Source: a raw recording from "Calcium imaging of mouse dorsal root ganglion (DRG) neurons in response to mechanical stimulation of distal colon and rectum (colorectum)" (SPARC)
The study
The authors image mouse dorsal root ganglia (DRGs) still connected to the colorectum ex vivo. They apply distension, mucosal shear and then chemicals, to characterise responding neurons and map their location across thoracolumbar and lumbosacral ganglia.

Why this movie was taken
It is one of many recordings, here the T12 ganglion of a 15.7-week female, saline group. The stimulus, read from the file name, is fluid flow along the colorectal lining (mucosal shear; 20-30 ml/min in the record); its onset time is not recorded. VGLUT2 sensory neurons express GCaMP6f (brighter when calcium rises); only a small share of a ganglion's neurons serve the colon. Top: widefield fluorescence, reduced in size. Bottom: same field, aligned, showing each spot's rise over baseline relative to its surroundings (black none, white 4%), lightly smoothed. It hides field-wide changes; focus shifts, movement or debris can light it up, and rings or crescents during shifts are probably dust. There are 175 frames, 0 to 34.8 s, one kept in 12 of 2100, so brief events can be missed. Scale not recorded; the record's pixel size and frame rate do not fit this file.

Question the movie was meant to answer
Do any neurons in this ganglion change calcium during colorectal mucosal shear, and if so which, where and when?

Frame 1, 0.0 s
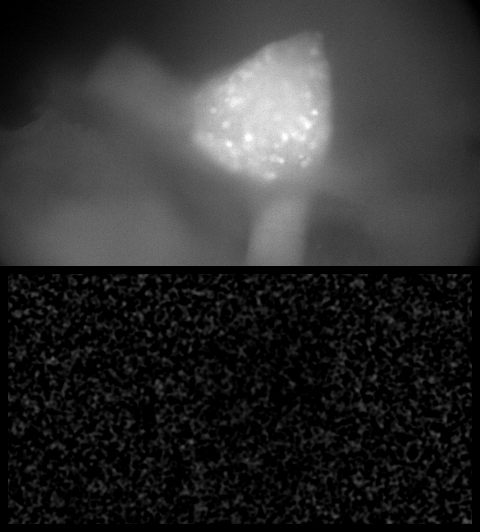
This T12 dorsal root ganglion holds the cell bodies of sensory neurons, each sending one axon branch to the periphery and another to the spinal cord. Two dimmer, blurred bands of tissue join the ganglion and are probably its nerve or root connections, though the frame cannot say which is which. A small minority of thoracolumbar neurons reach the colorectum, where flow along the lining can deform their endings and open mechanically gated channels. If that triggers action potentials, they travel up the axon and into the soma, where voltage-gated calcium channels open and GCaMP6f brightens. In DRG somata the rise is typically fast and the decay slower, so the experiment asks which cell bodies light up when fluid shears the mucosa.

At present the ganglion looks quiet. Dozens of VGLUT2-lineage somata stand out, mostly toward its margins, over a diffuse glow probably from deeper, out-of-focus neurons and fibres. Their differing brightness need not mean firing: reporter level, resting calcium, depth and autofluorescence all contribute. The rise-over-baseline map shows only fine noise, no weaker outside the ganglion than within it, so no soma is detectably raising its calcium. Whether flow has begun is unknown.

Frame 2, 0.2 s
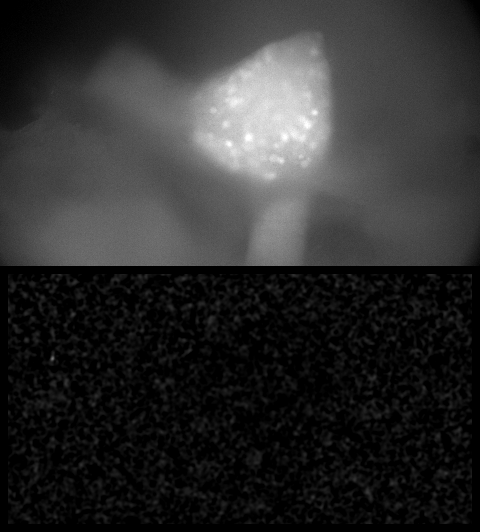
The ganglion's neurons remain at rest, with no soma detectably raising its calcium over these 0.2 s. The same cell bodies keep their relative brightness, and over the ganglion the rise map still shows only fine noise. The one spot that stands out lies well away from the ganglion, near the dark edge of the surrounding tissue beyond the blurred side band. No cell body is visible there, so it is probably drifting debris or slight movement of that edge rather than a sensory neuron firing.

A quiet ganglion fits either flow that has not yet started or a lack of shear-sensitive colorectal afferents among the somata in focus. This interval is too short to tell these apart, and a weak rise of one or two action potentials could stay below the noise.

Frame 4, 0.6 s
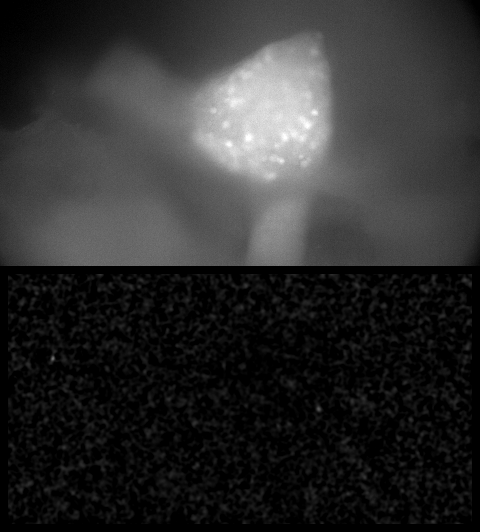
One neuron near the ganglion's margin is probably starting to raise its calcium. A compact spot at the ganglion's edge, on the side bearing the brightest cluster of somata and slightly beyond that cluster, is faint at 0.4 s and reaches about 1.3% at 0.6 s, roughly twice the strongest noise elsewhere in the ganglion. A soma firing a few action potentials could brighten this quickly, as calcium enters through voltage-gated channels and binds GCaMP6f. The spot is small and has lasted only two sampled frames, so a slight shift of the bright ganglion edge is not yet excluded, although the ganglion as a whole has hardly moved. A real transient should outlast the spikes and decay on a cell body.

The other somata show no detectable rise. The spot outside the ganglion has stayed in place with little change, so drifting debris now looks less likely than a fixed feature or slight tissue movement. Nothing yet links either spot to mucosal shear.

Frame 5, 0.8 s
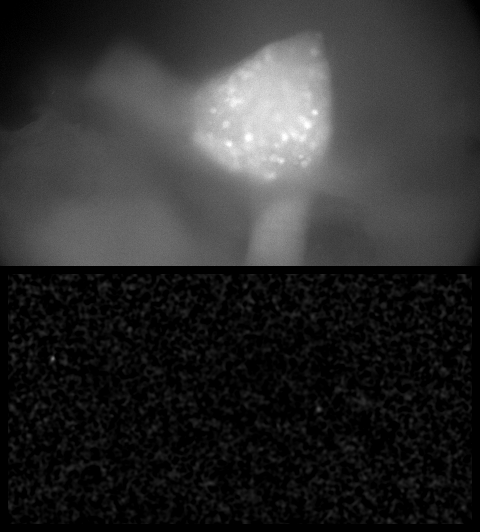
The candidate neuron at the ganglion's margin is probably holding a small calcium rise. The same spot, just inside the edge beyond the brightest cluster of somata, stays at about 1.3% at 0.8 s, the level it reached at 0.6 s. Its persistence in the same place makes random noise unlikely. A plateau over 0.2 s would fit a soma that fired a few spikes, because GCaMP6f releases calcium and pumps clear it more slowly than the channels let it in.

Persistence alone does not prove firing, though: the spot outside the ganglion also persists, without any evident soma. A sustained displacement of the ganglion could do the same, but its outline has not moved measurably and the rest of this margin has not lit up, so a local source is more likely. A decline back to baseline would strengthen the case.

No other soma shows a rise that stands out from the noise, so there is no sign of a population response, and a link to mucosal shear remains untested.

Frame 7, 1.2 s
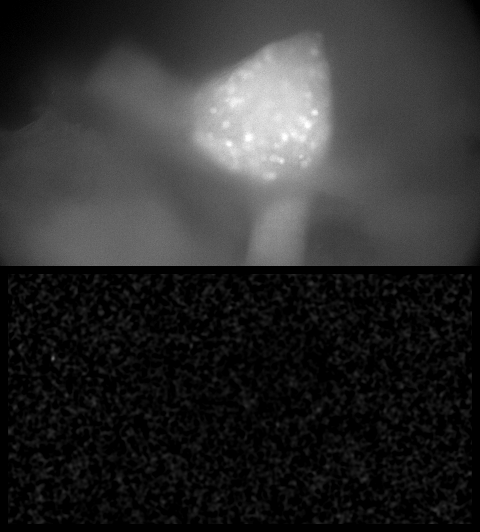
The candidate neuron at the ganglion's margin is probably clearing a brief calcium rise. The spot falls steadily from about 1.3% at 0.8 s to 1.0% at 1.0 s and 0.8% at 1.2 s, where it is only just above the noise. It never climbed beyond its level at 0.6-0.8 s, so long repetitive firing with calcium building up in the soma is unlikely. A rise within about 0.4 s and a slower decay are what a few spikes should produce, since GCaMP6f dims as calcium is pumped out and buffered.

Movement is a weaker explanation. The ganglion has held its position and sharpness since the start, and the change is confined to one point smaller than the bright somata beside it, so the source may be a small or partly buried cell. The spot outside the ganglion persists with no soma evident there.

No other neuron shows a convincing rise. A single early event cannot be tied to shear when the flow onset is unknown.

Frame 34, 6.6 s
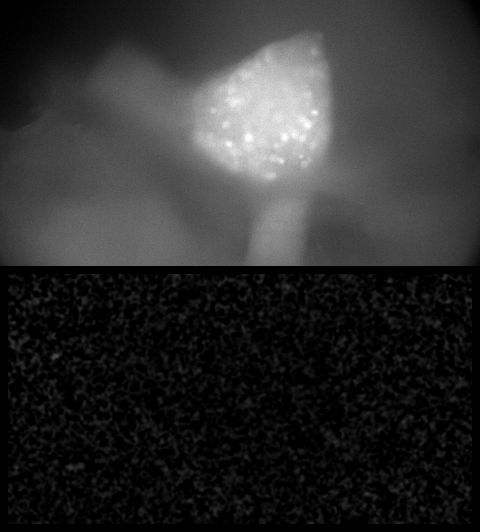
The marginal neuron probably fires again, weakly, before the ganglion settles. Its spot returns in the same place at 3.4-3.8 s, reaching about 0.9%, lower than the first rise, and fades into the noise within a second. Two small rises about 3 s apart on one point fit a cell firing occasional spikes better than random noise. The tissue is steady through this stretch, so movement explains them poorly.

No other soma shows a rise that builds and holds by 6.6 s. Two neighbouring somata at the lower margin brighten slightly together near 2.4-2.6 s and again at 5.8-6.2 s, then fade. Their shared timing fits a small focus change at that margin better than two independent calcium transients.

The spot outside the ganglion persists to 6.4 s, then weakens sharply at 6.6 s as the nearby tissue edge changes outline. That coupling, with no soma there, makes movement or a displaced speck the likely cause.

If flow has already started, it has not produced a sustained response in the somata in focus. Silent afferents, no colorectal neurons in this plane, or a later onset all remain possible.

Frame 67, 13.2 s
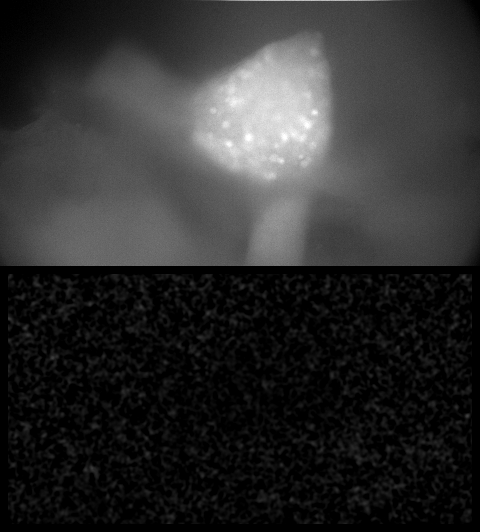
Something now begins to rock the tissue rhythmically, while the ganglion's neurons show no lasting calcium response. From 6.6-7.0 s the blurred tissue on both sides of the ganglion brightens and dims about once a second, with six pulses by 12.2 s. It had been almost still before, so the onset is abrupt. Ex vivo there is no heartbeat or breathing, and a pump or valve pushing fluid through the colorectum could tug on the attached nerves at this pace. That would make 6.6-7.0 s a plausible start of flow, but the fluid itself cannot be seen.

The largest jolt comes at 12.4-12.8 s: the ganglion blurs and dims for a moment at 12.6 s, and broad, faint rises appear along its border beside patches where the signal drops. They have largely gone by 13.2 s. A firing neuron should brighten a compact soma, so movement fits better. The spot outside the ganglion comes and goes in the same way.

No cell body brightens in step with the pulses or holds a rise through them, and the marginal neuron is silent. If flow has begun, no soma in focus responds promptly.

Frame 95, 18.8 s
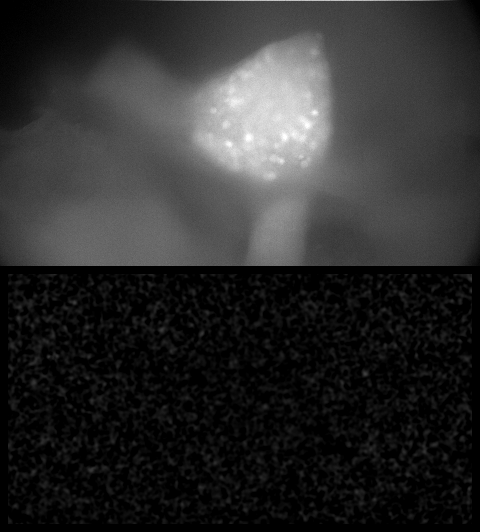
One neuron near the middle of the ganglion probably raises its calcium and recovers: the first sustained candidate response of the recording. A compact, soma-sized rise emerges at about 13.2-13.4 s, climbs to roughly 1-1.5% by 14.4-15.2 s and fades into the noise by about 18 s. Some two seconds of climb suggests repeated spikes letting calcium in faster than it is cleared. The slower fade fits firing that stops or slows while pumps and mitochondria remove calcium. No distinct bright cell body marks the spot, so the neuron is probably dim at rest or deep, and haze above it would shrink the measured rise.

The tissue meanwhile keeps rocking once a second. The patch beyond the lower margin falls below its surroundings at 17.8-18.0 s and rises by 18.6 s, as part of that rhythm. The neuron does not follow the separate pulses: it makes one smooth rise and fall across about five of them, so movement explains it poorly.

If the rocking marks flow along the mucosa, this neuron responds about 6 s after it starts, while it continues. That is late for an ending excited directly by the first flow, and a spontaneous burst could look the same.

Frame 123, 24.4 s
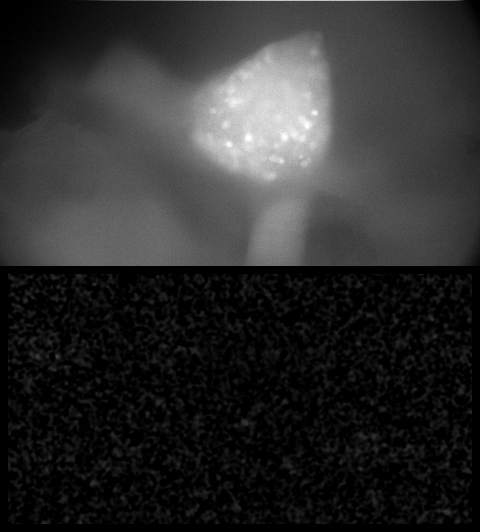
A second neuron, in the lower part of the ganglion, may be raising its calcium. A weak rise emerges there at about 23.2-23.4 s and is still present at 24.4 s, at under 1%. It is compact but somewhat more diffuse than the earlier central rise and lies on no distinct soma, so its source may be a deeper cell. Holding for a second in one place makes noise unlikely, although it is too faint to call firm. The central neuron has meanwhile stayed at rest, and so has the marginal candidate.

The tissue keeps rocking and its rhythm is slowing, from about 1.0 s between pulses to about 1.4 s, while the pulses grow stronger. In the blurred tissue beyond the lower margin, patches rise at 23.2-23.4 s, fade, then fall below their surroundings at 23.8-24.2 s. The lower neuron begins on one of these stronger pulses, so local movement could contribute, but it does not reverse with the tissue and earlier pulses left no signal at this point.

If the rocking is pump-driven flow, the second candidate appears some 16 s into it.

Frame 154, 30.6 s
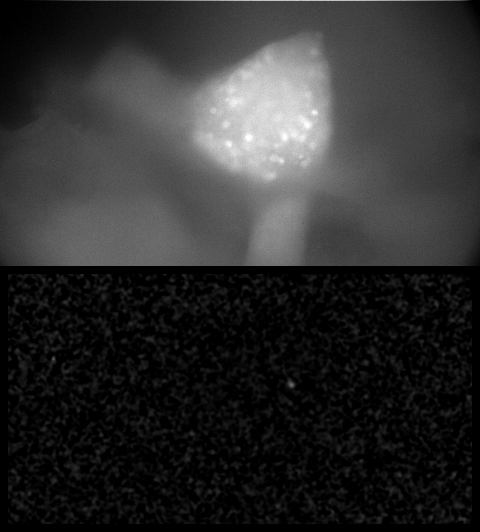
A third neuron, just interior to the brightest cluster of somata, now raises its calcium, the clearest candidate so far. Its compact, soma-sized rise emerges at 28.4-28.6 s and climbs to a little over 1% by 30.6 s. A climb lasting two seconds suggests repeated spikes whose calcium adds up. No distinct bright cell body marks it, so the neuron is probably dim at rest or deep.

The lower neuron stays active too. Its weak rise holds to about 26.2 s, ebbs, and swells again at 27.2-27.8 s and 29.4-30.2 s. The first swells fall near tissue pulses at 24.8, 26.2 and 27.4 s, so movement may contribute to them. The last comes after the pulsing, which supports a calcium signal of waxing and waning firing.

The rhythmic rocking stops at about 27.8 s, leaving only small shifts in the patch beyond the lower margin. The third neuron therefore begins within about a second of the stop. If the rocking marked flow, this could be a response to flow ending or to the change in pressure as the colorectum relaxes. It could also be a late or spontaneous burst. Movement is unlikely, because the tissue is now nearly still.

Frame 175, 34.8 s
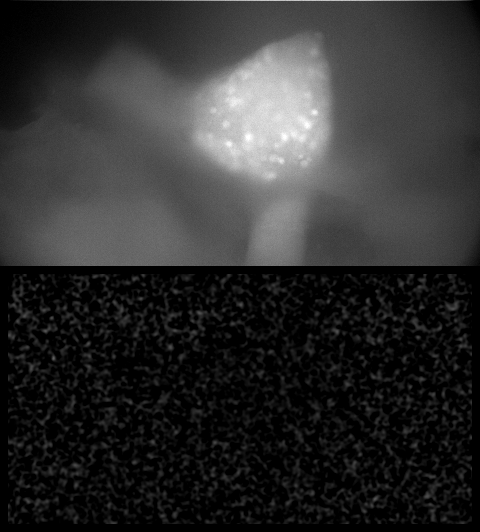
The neuron beside the bright cluster reaches its highest calcium and then recovers. Its rise keeps growing after 30.6 s to nearly 2% at about 32 s, falls from about 33 s and is lost in the noise from about 34 s. A climb of over three seconds followed by a drop of one to two fits sustained firing that ends, with pumps and mitochondria then clearing calcium and GCaMP6f dimming. The tissue is nearly still throughout, and the spot outside the ganglion does not share this time course, so movement is an unlikely cause.

The lower neuron swells weakly twice more, at 31.2-31.4 s and 32.4-33.2 s. Swells 1-2 s apart, without the earlier tissue pulses, suggest intermittent firing, though each is barely above the noise. The final frame's stronger noise could hide weak signals, but both neurons had faded before it.

Three neurons thus give sustained candidate responses, one after another: central, lower, then beside the bright cluster. So few active cells would fit the sparse colorectal supply. Their different times argue against a single shared onset response, and without a logged flow onset or a repeat of the stimulus none can be firmly called a shear response.

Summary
The T12 ganglion's sensory neurons should report colorectal stimulation in steps: a deformed ending fires spikes, these reach the soma, calcium enters, and GCaMP6f brightens. Nearly all visible somata stayed near resting calcium, but three neurons gave sustained, compact rises, one after another. One near the middle of the ganglion rose at about 13.3 s, peaked near 15 s at 1-1.5% and was gone by 18 s. One in the lower part, weaker and less certain, rose at about 23.3 s and waxed and waned to about 33 s. One just interior to the brightest somata rose at 28.4-28.6 s, peaked near 32 s at about 2% and was gone by about 34 s. A brief marginal rise at 0.4-1.2 s, repeated weakly at 3.4-3.8 s, came first.

Tissue beside the ganglion pulsed from about 6.8 to 27.8 s, 19 times at 1.0-1.4 s intervals, and was nearly steady before and after. Pulsatile delivery of the shear flow is a likely source, which would date the stimulus. In the distension recording of the same ganglion, the tissue shows one slow shift but no such rhythm.

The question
Yes, probably a few neurons change calcium, but a link to shear is not proven. If the pulsing marks flow, the central neuron responds about 6 s into it, the lower one about 16 s into it, and the one beside the bright cluster within about a second of its end. No soma was seen to respond at the start of pulsing or hold a rise through it. In the distension recording, the central and lower positions stay quiet and the third gives only one small rise, so the first two would fit shear-selective (mucosal) afferents. Delayed, off and spontaneous responses all remain possible, and weak, deep or very brief events could be missed. The marginal neuron is active before the pulsing here and off and on in the distension recording, so it is probably spontaneously active rather than shear-driven.

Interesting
1. The pulsing starts and stops abruptly. Its intervals are near 1.0 s mid-bout and about 1.4 s at the end, where the pulses are stronger. A change in pump or valve timing could do this. Gut contraction is less likely if the usual bath was used, because it contains nifedipine (PMC6513768). I am fairly sure of the rhythm, although sparse sampling could disguise a faster one, and less sure of its source. Logging the pump would test it.

2. The three rises come about 6 s after pulsing starts, 16 s after it starts, and about 1 s after it stops. Each of the two clearer ones climbs for two to three seconds, whereas mucosal afferents usually give a brief burst to stroking (PMC6288476). Slow recruitment, responses to flow ending and chance firing could all explain this. My confidence is fairly high that these are local rises within the ganglion, and low that shear caused them. Repeated trials with varied flow duration and no-flow controls would separate the causes.

3. None of the three lies on a distinct bright cell body, while the conspicuous somata stay quiet. Resting brightness may be a poor guide to which neurons serve the colon, though haze shrinks the rises of deep cells. A neuron near the ganglion's tip that rises strongly (over 3%) in the distension recording shows no sustained rise here, as expected if distension and shear recruit different afferents. In mouse, mucosal afferents make up about 4% of mechanosensitive fibres in the splanchnic pathway but 25% in the pelvic (PMC6288476), so few shear responders at T12 are plausible. Confidence is moderate for the pattern and low for its cause. Retrograde labelling from the colon and comparison with L6-S1 ganglia would test it.

